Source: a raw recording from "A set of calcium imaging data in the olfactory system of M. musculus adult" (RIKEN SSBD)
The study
In vivo two-photon GCaMP imaging (variant not recorded) of the adult mouse olfactory system, from sensory neurons to mitral/tufted cells, comparing activity during different nasal airflows and during odors at several dilutions.

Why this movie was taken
It is one of many recordings, not chosen for what it shows, and may be uneventful. It films mitral/tufted cells in the olfactory bulb (dendrites in glomeruli, inferred) with amyl acetate 1:10000 under continuous airflow instead of sniff pulses (odor, dilution and airflow inferred from file labels; the odor itself may be pulsed). A companion recording uses periodic airflow. Both panels show the same 509 x 24 µm strip, 0.66 µm per pixel, enlarged 3x. Top, gray: fluorescence, fixed contrast, lightly smoothed. Bottom: dF/F against the mean of 41-46 s, 4 µm blur: black no change, red +30%, yellow +80%, white +150% or more, blue -25%, cyan -50%. 188 frames, 0.106 s apart, each the mean of 3 scans, cover 41.0-60.8 s of a 315 s recording. Odor onset, first of six, is inferred at about 48 s, not recorded. No breathing trace; no motion or bleaching correction; detector offset not subtracted.

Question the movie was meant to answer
Does mitral/tufted fluorescence change around odor presentation under continuous airflow, and if so where and when?

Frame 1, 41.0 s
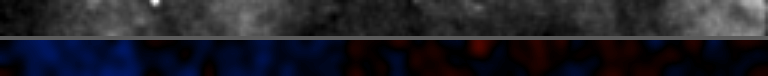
Mitral and tufted cells, the olfactory bulb's output neurons, are being filmed through a narrow strip probably crossing several glomeruli. In each glomerulus, axons of sensory neurons sharing one odorant receptor release glutamate onto the tufted apical dendrites of these cells, while periglomerular and short-axon cells shape the input, largely by inhibition. Depolarization and spikes let calcium into the dendrites, and GCaMP brightens within tenths of a second and dims more slowly, so it reports activity smoothed in time. Inhaled air normally delivers odor in pulses, and airflow alone can excite some sensory neurons mechanically. Here the flow is steady, which tests whether dilute amyl acetate can drive the output cells without sniff-timed input.

The network is now in its pre-odor state, about 7 s before the inferred onset. Broad brighter patches, tens of micrometres wide, suit dendritic tufts separated by dimmer tissue, although resting brightness also reflects GCaMP expression and focus. Activity is not perfectly flat: the tufts toward one end sit modestly below their own 41–46 s average, while parts of the middle are slightly above theirs. That could be spontaneous, locally shared fluctuation, but small tissue movement or noise in dim areas could do the same, and one frame cannot separate them.

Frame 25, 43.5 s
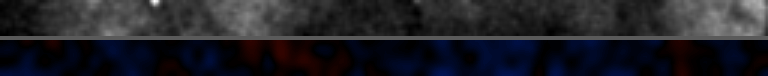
The output cells remain in a fluctuating resting state, with no lasting change before odor. The bright tufts at the far end move first, rising about 7% above their average at 42.1 s and about 10% at 42.5 s, falling back by 42.7 s and lifting again by about 6% at 43.1 s. The tufts near the dimmer end, which began below their average, peak about 11% above it at 42.6 s and are slightly below it by 43.5 s. A separate stretch past the middle is briefly up by about 5% at 42.7 s, just as the far tufts have dropped.

These swings are small, roughly 5–10%, but each spans tens of micrometres or more, and they do not all coincide. That weakens pixel noise or a strip-wide brightness change as the explanation. Dendrites in one glomerulus share sensory input and are electrically coupled, so spontaneous or airflow-driven activity could probably lift a tuft together. The compact bright spot stays put, which argues against large sideways movement, but slight focus shifts remain possible. Any odor response must exceed or outlast this background.

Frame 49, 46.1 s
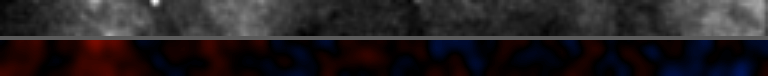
The output cells are still in their pre-odor state: no tuft group makes a lasting change, and the brightening at 46.1 s is so far another brief swing. The tufts near the dimmer end rise about 7% at 44.0 s, fall about 5% below average by 44.4 s, hover near it, then rise again by about 6%, to some 15% in places. The bright tufts at the far end flip within about 0.4 s too, and are about 6% low when the first group is high at 44.0 s, but across the whole period the two groups are not consistently opposed.

Calcium could produce such swings if tufts fire in short, locally shared bursts. However, dropping from a rise to below average within 0.4 s is quick for many GCaMP variants, and a thin oblique process stands out more sharply during the near group's rises. That process could be an active dendrite, but slight focus movement would also sharpen it and is now a stronger alternative. Tilting of the whole strip is less favored, because near and far tufts vary almost independently. A convincing odor response would have to persist across several such swings.

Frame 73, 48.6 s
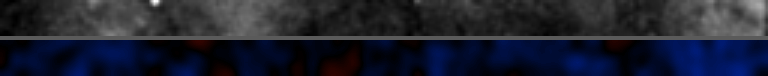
The output cells show no excitatory odor response by 48.6 s, about 0.6 s after the inferred onset. Most of the strip now sits slightly below its pre-odor average, by about 9% in the bright tufts at the far end and about 5% in the middle and in the tufts near the dimmer end. Periglomerular and short-axon cells can suppress output cells outside strongly driven glomeruli, so early inhibition is possible. However, the far tufts had already dipped about 5% at 47.3 s, before the inferred onset, and recovered by 47.8 s. The dip that has built since about 48.3 s includes the middle as well as the tufts, so continuing fluctuation, focus drift or slight bleaching explains it at least as well.

The tufts near the dimmer end repeat their swing: about 7% low at 46.9 s, 4% up at 47.8 s, 5% low again at 48.6 s. The thin oblique process again stands out most at the peak, which strengthens the focus-movement explanation without excluding calcium. Odor may also still be travelling to the epithelium, since its arrival time is unknown.

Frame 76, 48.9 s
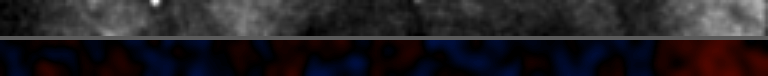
The bright tufts at the far end have swung from about 9% below their pre-odor average to about 6% above it, possibly the first sign of odor drive, about 0.9 s after the inferred onset. They recover to about 2% below average by 48.7 s, pause, then rise across the group in one step between 48.8 and 48.9 s. The middle of the strip stays patchy around average, and the tufts near the dimmer end only return to theirs. The quick recovery from the dip gives no support to sustained early inhibition there.

If odor has arrived, sensory axons of one receptor type could be exciting this glomerulus's output cells together, and the calcium entering their shared tuft would brighten GCaMP locally. However, the rise is smaller than this group's largest pre-odor swings, so focus movement or spontaneous activity remains as likely. Persistence or further growth over the next second would favor an odor response.

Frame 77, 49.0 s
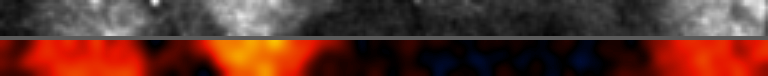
Output cells in at least three separate tuft groups are now strongly excited together, about 1 s after the inferred onset, probably the start of the odor response. Between 48.9 and 49.0 s, the tufts near the dimmer end jump to roughly 30% above baseline, the far-end tufts from about 6% to 30%, and the group next inward from the near tufts to about 50%, the strongest of the three. These rises clearly exceed the pre-odor swings. The far group's small step at 48.9 s did not, so whether it was an early start or one more fluctuation cannot be told; in this frame the inward group is furthest ahead.

The long middle stretch stays at baseline and the narrow gap between the first two groups rises by less than 10%, while the compact bright spot holds its place, which argues against movement. This patchiness fits sensory axons of several receptor types releasing glutamate-driven excitation onto their own glomeruli, with calcium entering each shared tuft. Airflow alone could also do this if the odor valve changes nasal pressure; persistence is still untested.

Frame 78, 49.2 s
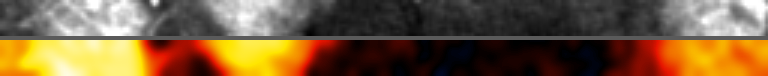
The odor-timed excitation is still building, and the tuft groups now differ clearly in how fast they rise. The tufts near the dimmer end more than triple their change, from about 30% to 115% above baseline, overtaking the next group inward, which was furthest ahead at 49.0 s and reaches about 80%. The far-end tufts climb least, to about 60%. An early start therefore does not predict the steepest rise, as might happen if receptor affinity, sensory convergence and local inhibition differ between glomeruli.

Dendrites at the strip's very edge, only about 12% up at 49.0 s, now reach about 65%, so they trail the near tufts by a small fraction of a frame at most. They may belong to a neighbouring tuft or to the same one recruited more fully. Thin processes in the first group brighten, as does one crossing the gap beside it, as expected if calcium fills the dendrites. The middle stays near baseline, so neither a strip-wide brightness change nor uniform recruitment fits. Steady airflow evidently does not prevent a strong response, though a valve-related pressure change remains possible.

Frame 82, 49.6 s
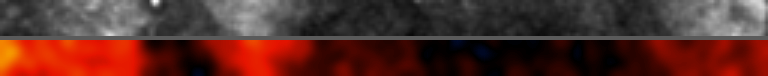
The output cells' excitation peaks at 49.3 s and then collapses, so the first response is a brief burst rather than a sustained rise. The tufts near the dimmer end reach about 140% above baseline and the far-end tufts about 75%, while the next group inward hardly grows. By 49.6 s these have fallen to roughly 30%, 15% and 27%. At the strip's very edge a round profile about 10 µm across, probably the cell body of a tufted cell beside the glomerulus or a thick dendrite in cross-section, is still about 55% up. It rose with the near tufts but relaxes more slowly, as a larger compartment or a longer-firing cell would.

The fast decay of the large tufts probably means that drive to several glomeruli stopped abruptly. Local inhibition, the end of a shared burst, or air movement persisting despite steady flow could all do this; receptor adaptation alone would probably be slower. GCaMP must be clearing calcium quickly, so the fast pre-odor swings are less decisive evidence for focus movement than I suggested. A stretch just beyond the inward group has meanwhile crept up to 8–9%, small but above its own background, while the rest of the middle stays at baseline with no convincing suppression. Whether the burst repeats will help separate these explanations.

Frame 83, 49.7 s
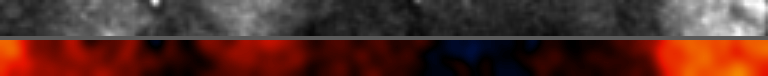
The far-end tufts are re-excited while the other output cells are still relaxing, so odor drive has not simply ended everywhere. In about 0.1 s this group jumps from roughly 15% to 45% above baseline, as steep as its rise at 49.0 s. Meanwhile the tufts near the dimmer end and the next group inward both fade from about 30% to 15%, and the very edge keeps declining. The new signal stops sharply at the far group's inner border, as expected if calcium enters the dendrites of one glomerulus.

This steep rise comes about 0.6 s after the group's first, when all three groups rose within a frame of one another, so a separate restart here is new. Renewed sensory input, perhaps paced by residual air movement, could be reaching this more easily recruited glomerulus first; recovery from local inhibition could also restart it. If the other groups follow within a frame or two, shared pacing is favored. Part of the middle dips only slightly below baseline, too little to call suppression.

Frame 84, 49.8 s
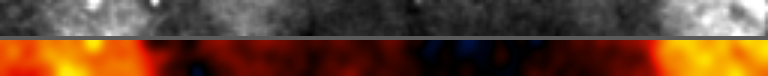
The output cells near the dimmer end are now re-excited too, about 0.1 s behind the far-end tufts, so a second burst is under way in two separate tuft groups. The near group jumps from roughly 15% to 55% above baseline, up to about 80% in places, while the far group continues up to about 65%. The delay from first to second steep rise is about 0.6 s in the far group but about 0.7 s in the near group, and the far group's lead is much clearer now than in the first burst. The groups are therefore not locked to one fixed interval. A shared but loose drive, such as residual air movement or a bulb-wide network oscillation, could do this, as could separate recovery of each glomerulus from inhibition; two bursts cannot decide.

The next group inward, which briefly led the near group at 49.0 s, has not rejoined and fades to about 10%. Local inhibition or weaker, adapting sensory input could hold this one back, or it may simply be late. The near group's sharp inner border and the quiet middle argue against tissue movement.

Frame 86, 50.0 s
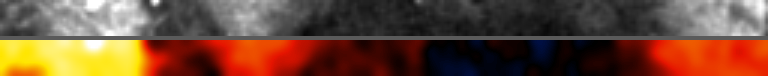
The second burst is now passing through the tuft groups in sequence, so the output cells are not rising and falling together as they did around 49.3 s. The far-end tufts, first to rise, are already declining from about 65% to 40% above baseline. The tufts near the dimmer end peak at 49.9 s at roughly 130%, comparable to their first burst, and have eased to about 105%. The next group inward does rejoin, climbing from 11% to about 26% and then 35%, so it was late rather than left out, as I had suggested.

This group slightly led the near tufts in the first burst but now peaks about 0.1 s after them and at less than half its first size. A common input may still drive the glomeruli, while local inhibition or sensory adaptation could delay and shrink this one's response. The near group's almost full-sized second peak argues against general adaptation. The stretch just beyond the inward group holds near 8%, while the rest of the middle stays at baseline.

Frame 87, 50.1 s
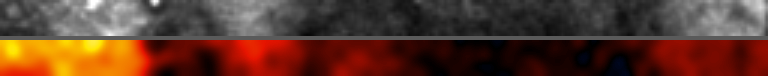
The second burst is now ending in all three tuft groups, with the far-end output cells shutting down first and fastest. Their dendrites drop from about 40% to 15% above baseline in 0.1 s, close to the trough before their last rise. The near tufts fall more slowly in proportion, from about 105% to 60%, and the next group inward eases from about 35% to 23%, so its weaker, later response is also brief.

The far group, first to rise in this burst, thus also leads the fall. This suits a drive that stops at slightly different times in each glomerulus, followed by rapid calcium extrusion. Local inhibition could shorten the far group's burst, but no tuft falls below baseline to show it. Losing over half the signal in one frame is fast for GCaMP, so a small focus shift may add to it. The stretch just beyond the inward group does the opposite, rising from 8% to about 13% while its neighbours decline. It lies well outside its own background, so it is probably a weak, slow excitation, perhaps of dendrites from a less sensitive glomerulus or of out-of-focus tissue. If the far group's 0.6 s interval were regular, it would rise again near 50.3 s.

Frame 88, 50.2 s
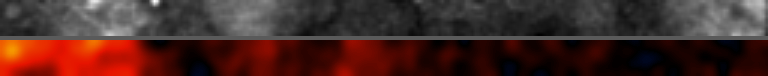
The second burst has ended completely in the far-end output cells, whose dendrites lose nearly all of their last 15% and return to about the pre-odor average. This is lower than their trough between the two bursts, so their calcium has time to clear fully before any third burst. Because their signal keeps falling rather than rebounding, a momentary focus shift is a less likely cause of the steep loss at 50.1 s. They do not go below average, so inhibition is still not shown.

The tufts near the dimmer end are still relaxing, from about 60% to 30%, and the next group inward drops to roughly 11%. The round profile at the strip's very edge again holds the most signal, about 55%, as it did after the first burst. This repeat favors longer firing or slower calcium clearance there, as expected of a cell body compared with thin dendrites. The stretch beyond the inward group stays near 12%, level with its neighbour and still well above its own pre-odor fluctuation, so its weak response outlasts the fast bursts.

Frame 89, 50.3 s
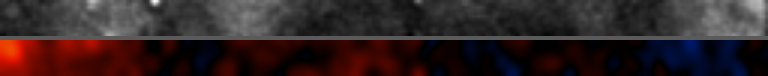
The output cells' second burst is almost over, and the far-end tufts have slipped just below their pre-odor average, by about 3% overall and up to 7% in places. Local inhibition by periglomerular or short-axon cells, or a pause in ongoing sensory drive, could lower their resting calcium in this way. However, the dip is still shallower than the one at 48.6 s, just before the first burst, so background fluctuation or focus drift explains it equally well.

The near tufts lose over half of their remaining signal, from about 30% to 12%, without undershooting. The round profile at the very edge still holds about 40%, again the slowest to relax. The next group inward is down to about 4%, lower than the stretch beyond it, which eases to about 7%. With calcium now low in most tufts, any third burst should stand out clearly.

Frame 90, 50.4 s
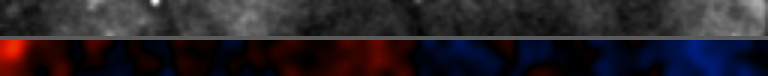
The near tufts' output cells have now cleared their second burst, falling from about 12% to within a few percent of the pre-odor average about 0.5 s after their peak. This is below the 15% left between the first two bursts, so calcium extrusion has had time to finish before any new drive arrives. The near tufts settle at baseline rather than clearly below it, so their burst so far ends without visible suppression.

The far-end tufts sink further, to about 7% below average, and part of the stretch inward of them dips slightly too. Because the dip reaches beyond one tuft, lateral inhibition or a broad pause in input is possible, but so is background drift. The round profile at the very edge is the only structure still strongly raised, at roughly 30%, keeping its slow time course, while the stretch beyond the inward group holds a weak 7%. No third burst has begun, although a repeat of the far group's 0.6 s interval would have brought one by now.

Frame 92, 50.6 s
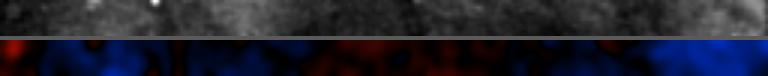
The output cells are sinking below their resting level instead of firing a third burst. The far-end tufts fall to about 13% below the pre-odor average. The dip now spans the whole group, has lasted four frames and is deeper than the one at 48.6 s. The near tufts also slip to about 6% below average, and the next group inward to about 3%, so the near burst's end without visible suppression held only briefly; 6% is still within those tufts' ordinary range.

The undershoot is strongest in previously excited tufts, while the middle stays at average, which argues against bleaching or uniform dimming. Local inhibition or loss of tonic airflow-driven input could lower resting calcium there, though focus drift remains possible. The round profile at the very edge still relaxes slowly, to about 15%, and the stretch beyond the inward group is back to a few percent. The far group's rise, due near 50.3 s if the first interval were regular, is absent, so the drive may be irregular or over.

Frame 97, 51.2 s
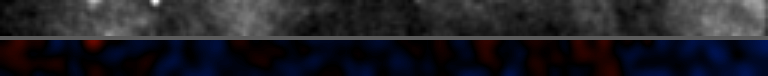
The output cells are drifting back to rest, without a third burst. The far-end tufts stay roughly 12–13% below their pre-odor average until 50.8 s, then climb over about 0.4 s to within about 4% of it. They have thus been low for nearly a second, longer and deeper than the dip at 48.6 s, so brief flicker is a poor explanation. The slow return, unlike the one-frame burst onsets, suggests gradual release from local inhibition or returning tonic input rather than a new volley of sensory drive. Slow focus drift could contribute, but the rest of the middle stays within a few percent of average throughout.

The near tufts are back around average by 50.8 s, and the next group inward follows by 51.2 s. The stretch beyond it loses the last 2–4% of its weak, slow rise. The round profile at the very edge holds 10–15% until 51.1 s before easing to about 5%. With 1.5 s since the second burst began, a regular 0.6 s drive has stopped, weakened or skipped twice.

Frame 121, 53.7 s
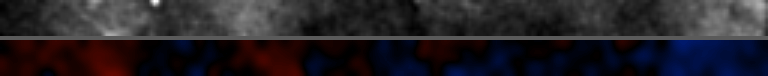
The output cells have returned to low-level fluctuation, with no third burst near the size of the first two. The far-end tufts swing from average at 52.0 s to about 7% low at 52.4 s, roughly 4% high at 52.8 s, then 6–8% low through 53.7 s. These dips recur without a preceding burst, but none is as deep as the 13% undershoot after the bursts, which therefore still stands out, whatever its cause.

The near tufts behave differently, staying mostly 4–9% above average from 51.6 s, with a brief peak of about 13% at 52.6 s. This outlasts their pre-odor swings, so weak tonic sensory drive or residual dendritic calcium entry is possible. However, the thin oblique process stands out when the group is high, as at 44.0 s, so a slow focus change explains it about as well. Tilt is less convincing, because the far tufts do not move consistently opposite to the near ones. The next group inward stays around average until a slight rise at 53.7 s. Strong drive thus appears confined to the first seconds after inferred onset.

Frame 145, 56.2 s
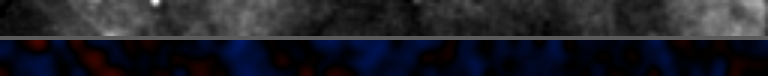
The output cells remain in low-level fluctuation without a third burst, and the weak elevation of the near tufts fades at the end of this interval. These tufts stay roughly 4–8% above their pre-odor average for most of the time through 55.7 s, shrink to a central patch by 55.8 s, and are about average at 56.2 s. They were thus raised for about 4 s, which could reflect weak tonic sensory drive that wanes, perhaps as odor clears, but its offset is unknown.

Tilt or focus drift explains this less neatly than before: near and far tufts rise together at 55.0 s, and at 55.4 s the near group stays broadly raised although its thin oblique process is faint. The strongest spot, about 23% at 54.1 s, sits on a bright structure at the strip's border, where slight movement could create it. The far tufts keep flipping within about 7% of average, mostly a little low, and the inward group and middle show only patchy changes.

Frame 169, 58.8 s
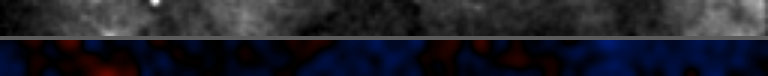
The output cells stay in low-level fluctuation about 9–11 s after the inferred onset, still without a third burst. The near tufts rise again between 56.6 and 57.2 s, by about 6–9% in several frames and up to 20% near the strip's border at 57.1 s, then return to a patchy average by 57.9 s. Their fading at 56.2 s was therefore one more swing, not a clear end of tonic drive as I suggested. The oblique process is sharp again at 57.1 s, which keeps focus movement among the stronger explanations.

The far tufts sit mostly 3–6% below average from 56.7 s on and reach about 10% low at 58.6 s. Reduced tonic input or lingering inhibition could do this, but the recovery after the bursts came first, so a delayed effect of them is unlikely. Slow tilt, with near tufts up and far tufts down, is possible for the small offset, but the two groups' swings are not opposed from moment to moment. The middle's broad rise of about 4% at 57.5 s is gone by 58.4 s, when most of the strip is 1–6% low, as slight bleaching or axial drift could also produce.

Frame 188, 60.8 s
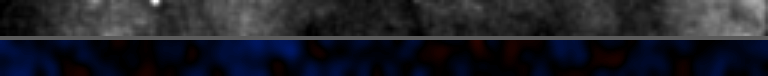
The output cells end the movie at rest, with only low-level fluctuation and no third burst. The far-end tufts sink to roughly 9% below their pre-odor average at 60.2 s, rise to about 2% above it at 60.5 s, and are near average at 60.8 s. That recovery weakens the lingering inhibition and bleaching I considered at 58.8 s. The near tufts rise by about 7% at 59.0 s and 5% at 59.8 s, no more than in their pre-odor swings, so focus movement remains at least as likely as calcium.

Under steady airflow, the only large response is thus two short bursts between about 48.9 and 50.4 s, in separate tuft groups, with a weak slow rise just beyond the inward group while the rest of the middle stayed quiet. Their timing probably reflects transient odor-driven sensory input, later cut short by adaptation, inhibition or loss of drive. The strip shows no steady rhythm before or after the bursts, so regular residual breathing is a weak explanation for them. Without an odor-free trial, a valve-related pressure change cannot be excluded.

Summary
Sensory axons sharing one odorant receptor excite mitral and tufted cell dendrites within a glomerulus, while local interneurons shape that drive. Calcium entering the dendrites brightens GCaMP. From 41 to 48.9 s the output cells showed only small fluctuations, mostly within 10%, some probably from focus movement. About 1 s after the inferred onset, three separate tuft groups rose together (49.0 s), the group next inward from the near tufts slightly ahead. The first burst peaked at 49.3 s, at roughly 140% above baseline in the near tufts, 80% in the inward group and 75% in the far tufts, and had fallen to 15–30% by 49.6 s. A second burst began in the far tufts at 49.7 s, reached the near tufts at 49.8 s and the inward group by 49.9–50.0 s, and had cleared from most tufts by 50.4 s. A stretch just beyond the inward group rose weakly and slowly, to about 13% at 50.1 s. The far tufts then sat up to 13% below average until about 51 s. Only low-level fluctuation followed, with no third large burst through 60.8 s.

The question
Yes: mitral/tufted fluorescence changes soon after the inferred odor onset, as two brief bursts between 48.9 and 50.4 s. The frames at 49.0 and 50.0 s show the increase in the near, inward and far-end tuft groups, while most of the long middle stretch stays within a few percent of baseline; 41.0 and 60.8 s show rest. The dip at 50.6 s is the far group's deepest and longest, and these tufts also dip after their bursts in the companion recording, so a post-burst undershoot is likely; inhibition as its cause is not shown.

The movie answers when and where clearly for this one presentation, but only partly whether odor caused the change. Odor timing is inferred, and there is no odor-free trial or breathing trace. In the periodic-airflow companion, the same three groups burst at about 48.6–49.8 s, while each air pulse alone gives only a small change that includes the middle. That makes a purely mechanical cause of the bursts less likely, though a valve-related pressure change is not excluded.

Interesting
1. All three groups burst twice despite steady flow, but the interval differs: about 0.6 s in the far, 0.7 s in the near and 0.85 s in the inward group. No comparable rhythm appears before or after. In rats, continuous nasal airflow did not induce a slow bulbar rhythm [PMC3027679]. A brief network oscillation or glomerulus-specific recovery from inhibition is therefore a better guess than regular breathing, but still a guess. Record respiration and nasal pressure, and give odor-free valve openings.

2. Recruitment order changes. The first burst is nearly synchronous, with the inward group ahead by less than a frame. In the second the far tufts clearly lead by about 0.15 s and the inward group lags and shrinks to under half, while the near tufts respond almost fully again. Glomerulus-specific adaptation or local inhibition could do this. The second-burst order is secure, the first-burst order is not. Test with faster imaging of sensory axon input and output dendrites, all six presentations, and local GABA receptor block.

3. A round profile about 10 µm across at the strip's very edge, probably a cell body, rises with the near tufts but relaxes more slowly after both bursts, still about 15% up at 50.6 s. Slower somatic calcium clearance or longer firing could explain it; tufted cells of one glomerulus can differ in their response timing and duration [PMC6597857]. The slow decay is fairly secure, the cell type and cause uncertain. Image a wider field and compare soma and dendrite after direct stimulation.

4. After the bursts the near tufts stay about 4–9% up for roughly 4 s while the far tufts stay slightly low. The companion recording shows a similar pair of slow shifts, which favors an after-effect of odor over chance drift, but focus changes remain possible. Repeat over all presentations with motion correction.

